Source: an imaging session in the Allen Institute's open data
# Somatostatin cells that follow the picture, and a few that burst when the eyes move

Somatostatin (Sst) interneurons in visual cortex are usually described as a brake that vision itself applies: a picture excites pyramidal cells, these excite Sst cells, and the Sst cells inhibit pyramidal dendrites in return. Most of the 51 Sst cells in this mouse fit that description. Six did the opposite, falling when a picture appeared and rising in the blank that followed. Three of those six, all in the lateromedial visual area (LM), had a further surprise. They burst just after the mouse moved its eyes, even in front of a blank screen, and a picture could hold those bursts down. Yet particular moments of a film drove the same cells harder than a typical eye movement did, so they are visual neurons too, with unusual tastes.

## The circuit and the experiment

Other work has established the basic wiring. Sst cells collect excitation from many nearby pyramidal cells, through synapses that strengthen during repeated firing. They are inhibited by interneurons that make vasoactive intestinal peptide (VIP), and they inhibit those cells back. The two classes have complementary preferences, with VIP cells favouring weak stimuli and Sst cells strong ones (Millman et al., 2020, eLife).

The mouse was a four-month-old male whose Sst cells made the calcium indicator GCaMP6f. Over 19 earlier sessions it had seen the same eight natural pictures, in a task that rewarded licking when the picture changed. This was its first passive session, with the water spout withdrawn. For an hour, a picture appeared for 250 ms and gave way to grey for 500 ms. Each picture repeated several times before another replaced it. There were 352 changes and 197 unannounced omissions. Five minutes of grey came before and after, and a 30-second film, shown ten times, ended the session.

Four planes were imaged about 11 times a second. Three lay in primary visual cortex (V1), at depths of 75 µm (15 cells), 175 µm (20 cells) and 348 µm (6 cells). One lay in LM, at 275 µm (10 cells). Activity is given as ΔF/F, the rise in a cell's fluorescence as a percentage of its resting level. All measurements below come from this one session.

## 1. Two groups of Sst cells take turns

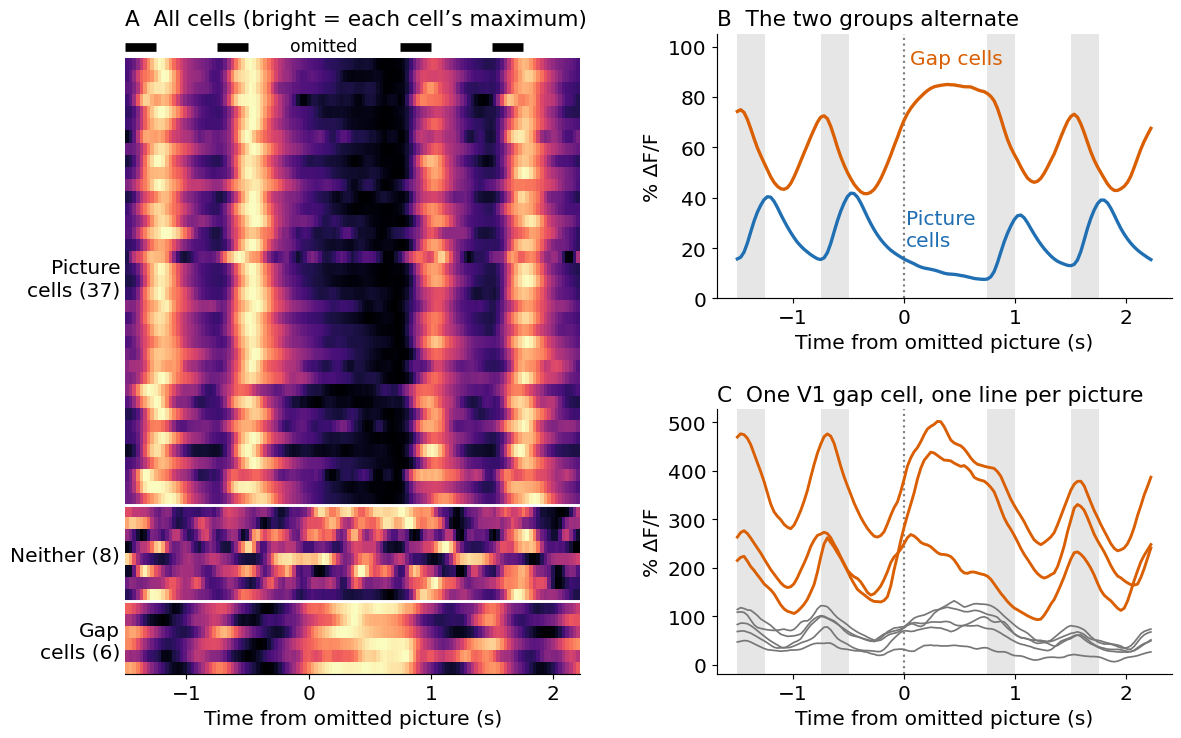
*Activity around an omitted picture. Black bars and grey bands mark pictures. In C, orange lines show the three pictures that were followed by the strongest activity.*

Thirty-seven cells (73%), here called picture cells, were excited by the flashes. Their signal began to rise about 55 ms after a picture appeared and peaked near 290 ms. When a picture was omitted they sank to their grey-screen level. This is the standard result for Sst cells viewing familiar images (Najafi et al., 2025, iScience).

Six cells (12%), here called gap cells, ran in the opposite phase. On average they climbed from 42% ΔF/F shortly after one picture to 70% as the next was due. If that picture failed to come, they continued to about 83% and stayed there until a real one arrived. The remaining eight cells met neither criterion.

Gap cells were mostly deep. They made up 5 of the 16 cells in the two deeper planes and 1 of the 35 in the two upper ones, although one of the deep planes was also the only view of LM. Five of the seven most active cells on the opening grey screen were gap cells, while most picture cells were nearly silent. On the closing grey screen, however, only one gap cell remained strongly active.

Rising activity between familiar pictures is the known signature of VIP cells (Garrett et al., 2020, eLife), and it is tempting to read it as expectation. Two things favour a simpler reading here. An omission only extended a climb already under way, with no separate burst. The climb also depended, in all six cells, on which picture had just been shown. Averaged over the hour, one V1 gap cell reached 230–456% after three of the pictures and only 31–59% after the other five. These cells probably receive a delayed input or rebound specific to the picture, on top of a background drive that comes and goes.

## 2. Three LM cells burst after saccades

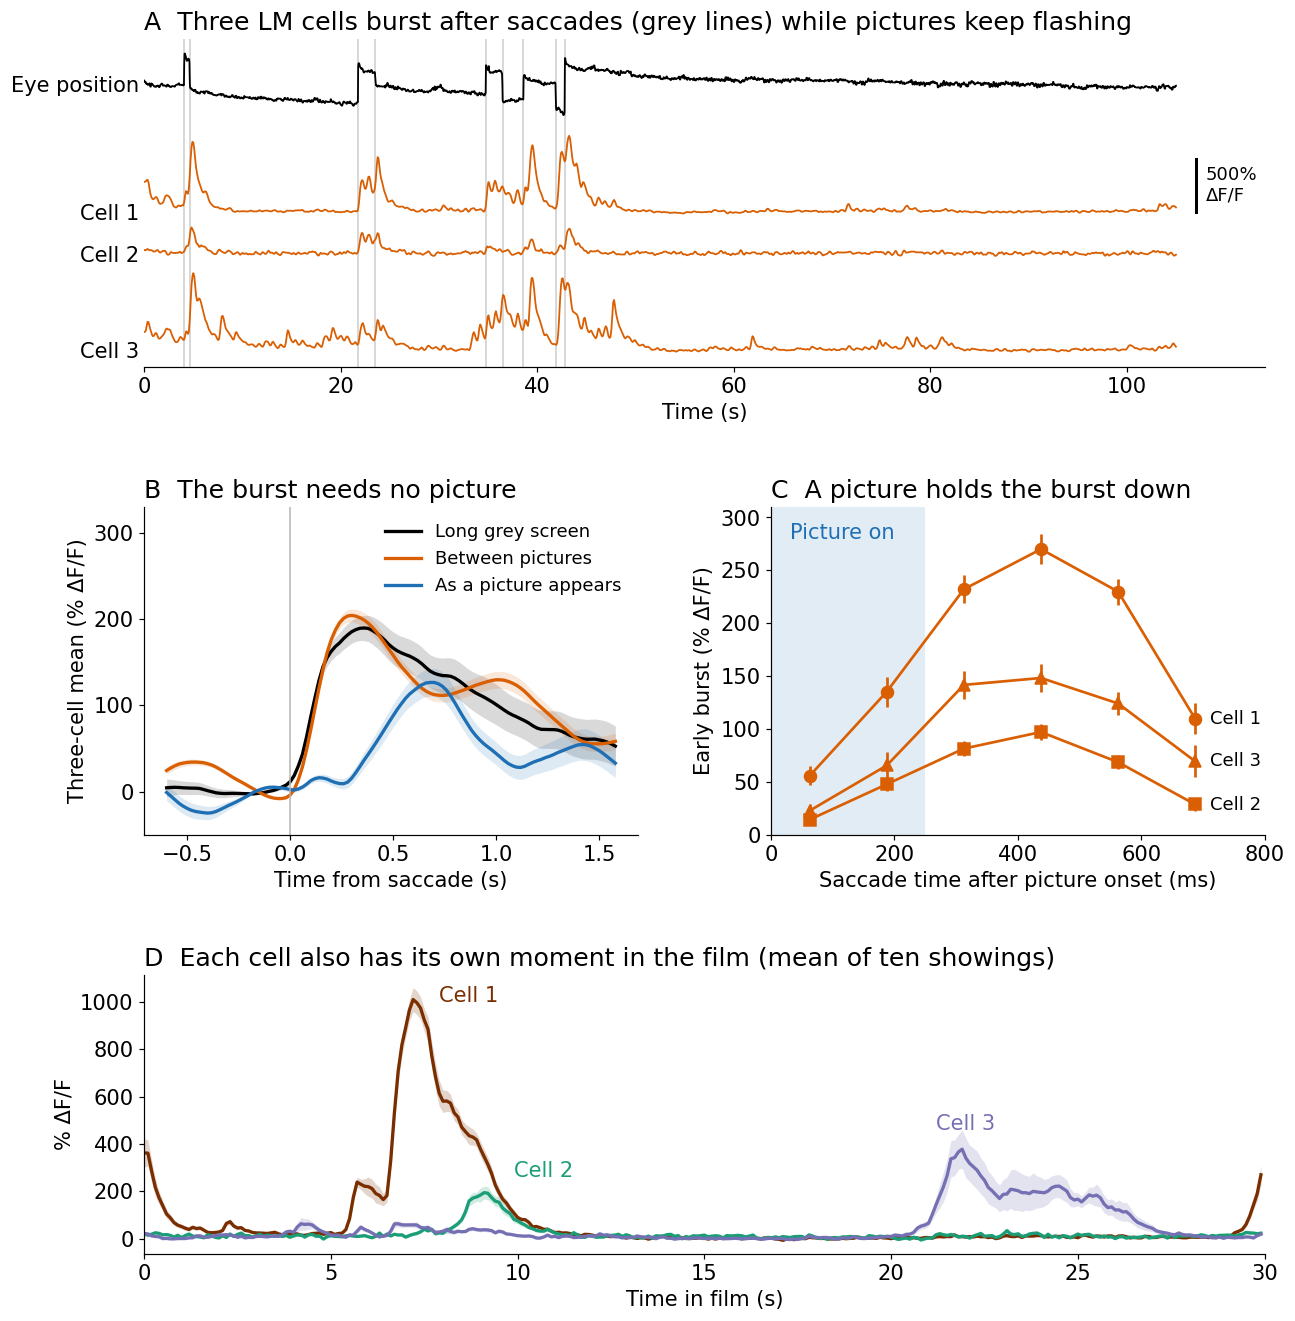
*The three LM gap cells. Shading in B and D and error bars in C are standard errors. In C, the ordinary rise and fall with the flashes has been subtracted.*

The mouse made 347 detectable saccades, or rapid shifts of gaze, during the hour of pictures. After a saccade, the three LM gap cells rose by an average of 189%, 60% and 134% ΔF/F, reaching half their peak within 130–200 ms. For comparison, the typical picture cell rose by 55% to its best picture. Of each cell's 100 largest peaks in that hour, 92, 97 and 76 came within a second after a saccade, where chance would give nine. Saccades predicted 39–64% of these cells' variance in held-out stretches of the hour. The pictures predicted 8% or less.

The burst needed no picture. After the 25 saccades made during the long grey periods it was at least as large, at 258%, 84% and 190%. Both horizontal directions worked, although during the pictures all three cells favoured the same one by a factor of 1.5 to 2.2. The size of the saccade made little difference.

Saccades often came with a dip in running speed, a small jolt of the brain or a widening of the pupil. Each of these, when it occurred without a saccade, raised the cells by 25% at most. Saccades made at a steady running speed gave the full burst. The three cells lay 46–180 µm apart and brightened 4 to 20 times more than the tissue around them.

The film drove them harder than an average saccade. Each cell had its own moment, about 7, 9 and 22 s into the clip, when it reached on average 1,000%, 190% and 380% ΔF/F, with no need for a saccade. Eight of the first cell's ten largest peaks in the whole session came during the film. These appear to be three separate, highly selective visual neurons.

Elsewhere the saccade effect was much weaker. Three other LM cells rose by 11–23%. In V1, 17 of 41 cells rose, typically by about 5%, and six fell, including two of the three V1 gap cells. Saccades predicted no more than 5% of any V1 cell's variance. Being a gap cell is thus not enough to make a saccade cell.

Mouse V1 is known to receive a non-visual saccade signal from the pulvinar nucleus of the thalamus (Miura and Scanziani, 2022, Nature), and a similar input could cause the LM bursts. A visual cause is just as plausible. The bursts followed the eye movement, and even a grey monitor has edges that sweep across the retina. A head movement attempted along with the saccade could also contribute.

## 3. A picture holds the saccade burst down

Saccades fell at all points in the flash cycle, which provided a natural experiment. When the eyes moved in the first 125 ms of a picture (53 saccades), the early burst was only 17–23% of its size in the middle of the grey gap (159 saccades). The eye movements were equally large in the two cases. The burst also shrank for saccades late in the gap, when the next picture was about to interrupt it.

Much of the suppressed response appeared later. After a saccade in the gap, the three-cell average peaked at 204%, about 0.3 s after the movement. After a saccade at picture onset it stayed almost flat until the picture had gone, then peaked at 128% at 0.68 s. The drive that follows a saccade seems to last at least half a second, and the picture blocks its effect for part of that time. During the film, which has no blanks, the 21 larger saccades evoked only 16–57% of the usual burst.

The burst is therefore not a response to the picture sliding over the retina, since saccades across a picture worked worst. A cell excited by the monitor's moving edge and suppressed by a screen full of detail could still behave this way. The likely mechanism of the suppression is inhibition recruited by the picture, or the withdrawal of an excitatory input. Which neurons are responsible is unknown. One guess about function is that these cells quieten pyramidal dendrites when the gaze shifts across an empty scene.

## 4. Picture cells respond most to the second flash

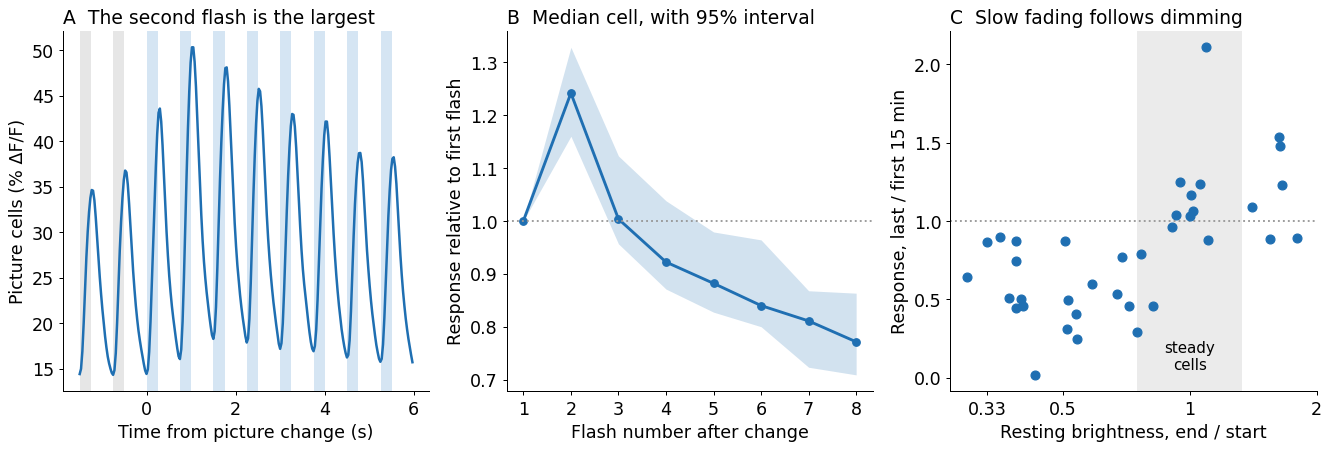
*A and B: the 37 picture cells after a change of picture, with the new picture shaded blue in A. B measures each rise from the level just before that flash. C: each cell's change in response over the hour against its change in resting brightness.*

A simple adapting neuron responds most to the first flash of a new picture. These cells peaked one flash later. Across 239 changes followed by eight uninterrupted flashes, the median cell's second response was 24% larger than its first (95% interval 16–33%). The second response was the larger in 31 of 37 cells, significantly so in 21, and only one cell significantly favoured the first. The eighth response, about five seconds after the change, was 23% below the first.

Leftover calcium exaggerates the decline but does not explain the increase. With the indicator's decay allowed for, the second response was still about 20% above the first, the third about 15% above and the eighth about 15% below. The increase appeared in all four planes and in both halves of the hour. It held whether the mouse was speeding up or slowing down, and when no saccade was near.

Two processes seem to overlap: a quick strengthening and a slower decline. Excitatory synapses onto Sst cells are known to facilitate (Stachniak et al., 2023, Journal of Neuroscience), and V1 contains both sensitizing and depressing Sst cells (Heintz et al., 2022, Nature Communications). Facilitation of inputs from pyramidal cells that are themselves adapting would produce this shape, though 750 ms is a long interval for such facilitation to bridge. Extra inhibition of Sst cells at the moment of change would produce it too. The decline is not quickly undone, since the response after an omission was 82–100% of the one before, depending on how calcium decay is treated.

The first flash of a new picture already drew about a quarter more response than the last flash of the old one. A change thus recruits these cells in two steps, 750 ms apart.

## 5. Preferences are sharp, local and stable over the hour

The picture cells did not simply report that something was on the screen. Thirty of the 37 gave more than half their best response to three pictures or fewer, and eight did so to only one. One deep V1 cell rose by 179% to its best picture and 20% to the runner-up. From a single held-out flash, the 51 cells identified the picture 96% of the time, against 12.5% by chance.

Neighbours in V1 had somewhat similar preferences. The correlation between two cells' responses to the eight pictures averaged 0.20 when they were within 100 µm across the cortical surface, 0.12 at 100–200 µm and 0.03 beyond that. The trend held for cells in different planes (0.17 near, 0.02 far), which argues against light leaking between neighbours. Flash-to-flash fluctuations were weakly shared and changed little with distance. They correlated at 0.11 within a plane, 0.08 across V1 depths and 0.03 between V1 and LM.

The probable reason for the shared preferences is the map of visual space: cells stacked in a column pool pyramidal cells that view the same part of a picture. In keeping with this, the responses of most picture cells varied with where the eye was pointing.

Over the hour, 26 of the 37 cells appeared to weaken, which looks like habituation. But the two upper planes seem to have drifted in depth, with some cells dimming while others brightened. The 20 picture cells that dimmed kept a median 50% of their early response. The 11 with steady resting brightness kept 104%, and the six that brightened reached 116%. There is thus no good evidence of slow habituation in picture cells, and response patterns from the first 20 minutes still identified 90% of flashes in the last 20. The two deep V1 gap cells did fade, losing about two-thirds or more of their climb while dimming by only 10–15%.

## 6. Faster running strengthens picture responses

With no reward on offer, the mouse still ran for 96% of the hour and covered about 730 m. The useful comparison is therefore between faster and slower running. Picture responses grew by a median 6% for every additional 10 cm/s, with 19 cells significantly enhanced and one reduced. Allowing for pupil size and gaze left the effect intact. This agrees with earlier findings that locomotion increases Sst activity during visual stimulation (Pakan et al., 2016, eLife), probably because the pyramidal cells that drive them respond more strongly.

The three saccade cells lost 23–37% of their activity per 10 cm/s, but mainly because saccades were more common at low speed. About three-quarters of that drop vanished without the five seconds after each saccade.

Speed and arousal also came apart. For 13% of the hour, in spells lasting up to two minutes, the mouse slowed from an average of 22 to 8 cm/s. Its pupil became 16% wider, the reverse of the usual relation, and its saccade rate rose from about five to ten per minute. The median picture response held steady in these spells (+1%), where speed alone predicted a fall of about 8%. Heightened arousal may have offset the slowing. One LM cell that belonged to neither group produced 67% of its 91 calcium transients in this small share of the time.

## 7. A film switches the V1 picture cells on and off together

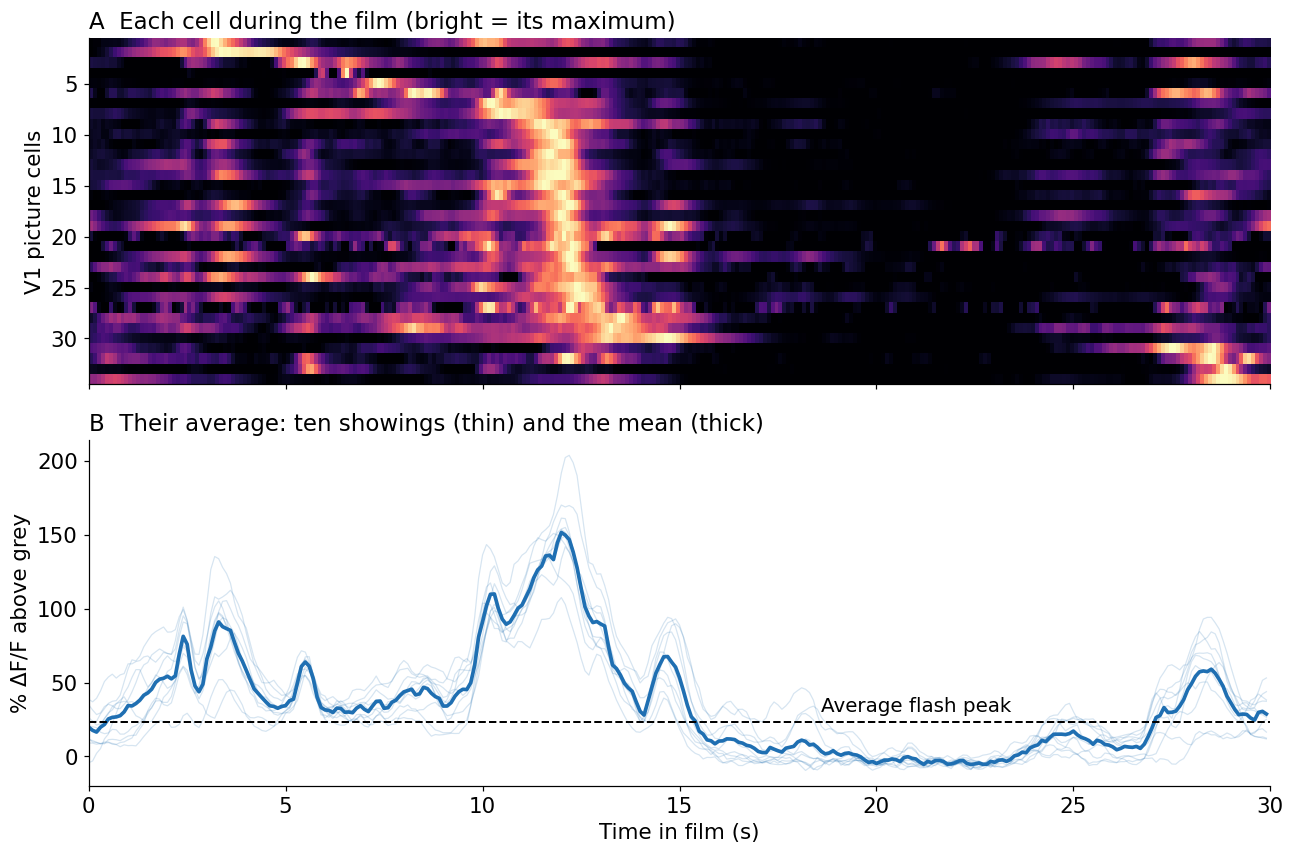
*The 34 V1 picture cells during the film, ordered in A by the time of their peak. The dashed line in B is their peak response to an average flash in the last ten minutes of pictures.*

Twenty-three of the 34 V1 picture cells peaked between 10.5 and 13.4 s into the clip. There the population reached about 150% ΔF/F above its grey-screen level, compared with 24% at the peak of an average flash. From 16 to 23 s, with the film still playing, it averaged just 1%. This contrast appeared on all ten showings, although mean running speed ranged from 6 to 24 cm/s between them. Two gap cells, one in V1 and one in LM, reached their own peaks during that lull.

The cells' time courses during the film correlated at 0.40 on average, against 0.09 for their preferences among the pictures. Much of that difference comes from falling silent together. Without the quiet stretch from about 16 to 27 s, the film value drops to 0.25, and counting a blank as a ninth picture raises the picture value to about the same. The cells agree about when there is something to respond to, and less about which scene is best. They probably share a dependence on contrast or motion while viewing different parts of the scene, but the film's frames were not available to test this.

Across both areas, 34 of the 37 picture cells were more active during the film than during the last ten minutes of pictures, with medians of 27% and 11%. That difference need not mean that film is a better stimulus, since pictures occupied only a third of the time and the pupil was wider during the film.

## What remains open

The second-flash peak and the picture selectivity rest on dozens of cells and hundreds of trials. The saccade result is very reliable within each cell, but it rests on three cells in one field, so it cannot show whether such cells are a feature of LM, of that depth or of this mouse. Their identity is also uncertain. This mouse line labels some fast-spiking parvalbumin cells, about 6–10% of labelled neurons in most cortical areas and layers and 3% in upper V1 (Hu et al., 2013, Frontiers in Neural Circuits), so some gap cells may not be true Sst cells. Recording such cells during saccades in darkness, and then identifying them molecularly, would show whether visual cortex has a class of Sst cell that carries an internal signal of eye movement.

